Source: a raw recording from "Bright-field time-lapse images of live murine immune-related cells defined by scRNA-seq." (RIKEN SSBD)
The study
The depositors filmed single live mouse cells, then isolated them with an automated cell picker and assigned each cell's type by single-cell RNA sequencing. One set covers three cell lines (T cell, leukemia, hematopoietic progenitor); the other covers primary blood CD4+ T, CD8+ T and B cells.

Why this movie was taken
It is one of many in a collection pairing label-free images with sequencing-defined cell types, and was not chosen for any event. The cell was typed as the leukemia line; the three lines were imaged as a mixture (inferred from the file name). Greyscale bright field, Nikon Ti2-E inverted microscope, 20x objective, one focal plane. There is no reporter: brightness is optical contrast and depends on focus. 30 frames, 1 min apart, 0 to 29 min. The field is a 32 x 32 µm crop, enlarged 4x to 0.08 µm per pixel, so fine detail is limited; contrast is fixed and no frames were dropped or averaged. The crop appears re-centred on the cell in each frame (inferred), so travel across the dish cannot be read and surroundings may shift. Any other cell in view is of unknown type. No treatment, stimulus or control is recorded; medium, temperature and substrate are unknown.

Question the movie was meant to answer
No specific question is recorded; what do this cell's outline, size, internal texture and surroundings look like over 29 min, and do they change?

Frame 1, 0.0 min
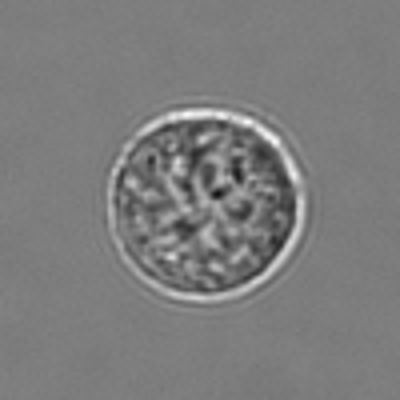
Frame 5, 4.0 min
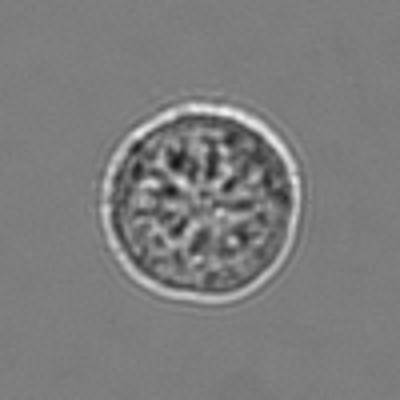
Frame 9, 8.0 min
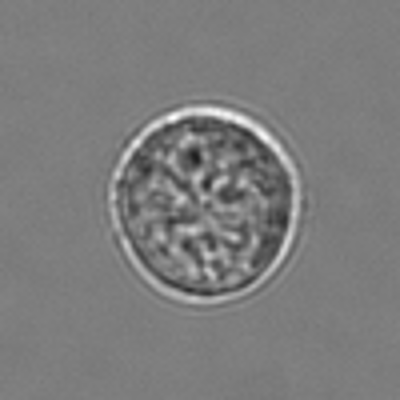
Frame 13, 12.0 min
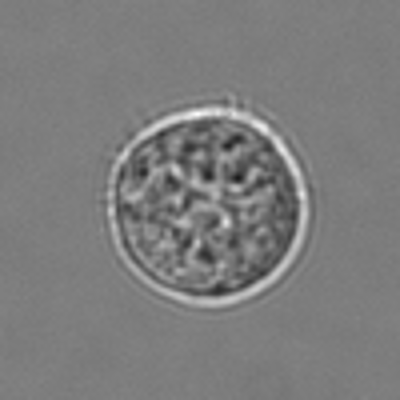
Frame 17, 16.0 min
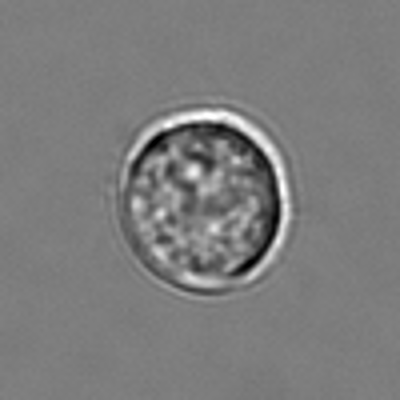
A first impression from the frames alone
Radial pattern may be a chromosome rosette or spindle seen down its axis. Seen: at 4-5 min short dark and bright spokes radiate from a smoother centre and stop before the margin; the pattern returns at 9 min, persists in part at 10 and is gone by 12, just before the outline narrows. Inference: the notes judged this pattern uninformative, but the later division appears to start along the line of sight, so the viewer would have been looking down a spindle. In general, condensed chromosomes viewed from a pole can form a ring with arms pointing outward, and mouse chromosomes with near-terminal centromeres suit this; organelles along astral microtubules are a second option. The final loss before narrowing would suit chromosomes leaving the plane at anaphase. If right, polar-view bright field could stage mitosis without a label. Sphere optics remains a serious rival.

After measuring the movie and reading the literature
Star-like pattern in a cell before division
In the one dividing leukemia cell examined, 3 of the first 16 frames, 8 to 13 minutes before the cell visibly splits, show a real pattern of short spokes inside it, which may be its chromosomes seen end-on, but nothing in this unlabelled movie identifies them.

What the spokes are cannot be tested here: there is no DNA or tubulin label, no focal stack, and only one dividing cell among the six movies opened. What follows is one cell.

The leukemia cell is round for about 16 min and then divides. Two overlapping bodies with opposite rim contrast appear at 17-18 min, so they lie at different heights and the division starts near the line of sight. By the end they are two rounded cells in contact.

Before this, short spokes point at the cell's middle. They are in the pixels. A centroid-fixed radial index reaches 0.38, 0.36 and 0.44 at 4, 5 and 9 min, above all 1,500 noise textures of the same spectrum (maximum 0.26). Giving each real patch of texture a random direction never reproduced them in 4,000 draws, and the values are unchanged at native resolution, so enlargement is not the cause. The spokes lie about 2-4.4 um from the centre, well inside the 7.4 um margin. Neighbouring frames at 4 and 5 min share texture.

The pattern is graded: a weaker radial bias occurs in most frames up to 10 min and again at 12 and 14 min. The fall after 10 min is significant in one band (p = 0.005) but not in a wider one (p = 0.069), with a cut chosen from the finding.

Chromosomes in a ring or rosette viewed from the pole would fit the central position, size and later division axis. A round non-dividing progenitor cell lacks the pattern in 30 of 30 frames, as do the daughters in 8 of 8 measurements. Simple refraction by a sphere is far too weak. But the spokes of 4-5 min cannot be found at 9 min, their number is the same in spoke-free frames, no distinct dark ring accompanies them, and the wide-band index tracks rim brightness, so focus contributes (rho 0.54). The projected area leaves its earlier range only at 14 min, so the link to anaphase onset is loose. Organelles arranged round the spindle would look similar.

Rosettes and equatorial rings are known from labelled cells (PMC5832872), and label-free tomography sees mitotic chromosomes but not HeLa arms (PMC6912651). The record mentions none of this. I judge the observation confirmed in 3 of 16 frames, a pre-division setting well supported, and chromosome identity a little under even odds. Label-free staging is a suggestion, untested. A DNA dye and focal stack in more dividing cells would decide it.

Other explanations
1. Organelles (mitochondria/ER) arranged round the spindle or along astral microtubules, seen from the pole: about 27%. For: granular, changing texture; similar timing. Against: spokes end at about 4.4 um rather than running into the outer cytoplasm. Not testable without labels.
2. Optics of a round cell, including focus: about 15%. Simple sphere refraction at relative index 1.02-1.06 gives at most about 3% radial stretch (index 0.03); diffraction and condenser effects were not modelled. The round control and round daughters lack it. But the wide-band index correlates with rim brightness, a focus proxy (rho 0.54, p 0.03), less clearly in the spoke band (rho 0.39, p 0.13); the strongest frame, 10, has an ordinary rim (173), while frames 11-12 have bright rims and weak or no spokes. Focus may modulate visibility.
3. Chance alignment: about 8%. Both nulls are exceeded, but there are only about two independent episodes and frames were picked by eye.
4. Projection, averaging or cropping: <5%. One focal plane, no projection or averaging, no dropped frames (record). Enlargement is excluded by the native-resolution repeat. Re-centring moves whole frames and cannot create spokes. Out-of-focus light from other heights does enter a bright-field plane, so structures at several depths may overlap.

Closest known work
Nearest: PMC5832872 (opened): prometaphase rosette and equatorial chromosome ring, which fills to become the metaphase plate. Same: ring/rosette chromosome arrangement in mitosis. Differs: labelled fluorescence and electron microscopy in HeLa cells. What is left as new is only a possible unlabelled, 20x bright-field sighting in one mouse leukemia cell.
PMC6912651 (opened): label-free refractive-index tomography shows mitotic chromosomes in live muntjac cells; in HeLa the arms could not be imaged and chromosomes looked like rod-like lumps. Same: unlabelled mitotic chromosomes have optical contrast. Differs: 3D tomography, 0.2 um lateral resolution. It cautions against reading arms here.
PMC11423871 (opened): chromosome positions perpendicular to the spindle axis in mouse egg (meiotic) spindles; indirectly relevant.
PMC11205186 (listing only): deep-learning detection of mitosis in phase contrast. PMC4554919 (listing only): ER partitioning with astral microtubules in fly neuroblasts; background to rival 1.

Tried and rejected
Matching the spokes of 4-5 min with those of 9 min by rotation and shift: no better than mirror images. Spoke count: same in spoke-free frames. Streak coherence by radius in polar maps: did not discriminate. Wide band (1-5.6 um) in the smaller control cell: driven negative by its rim, so the narrower band was used. First daughter splitting failed in frames 27, 28, 30 (values 0.55-0.62 at the junction); repeated with a two-way split, -0.25 to 0.15. T-cell nucleus in plate12_18, best over searched centres: up to 0.26, similar to spoke-free main frames (0.22-0.25) and below frames 5, 6, 10 (0.54, 0.44, 0.38; larger search). Mean-brightness ring: no clear difference. Projected area as a sharp anaphase clock: too variable before 14 min.

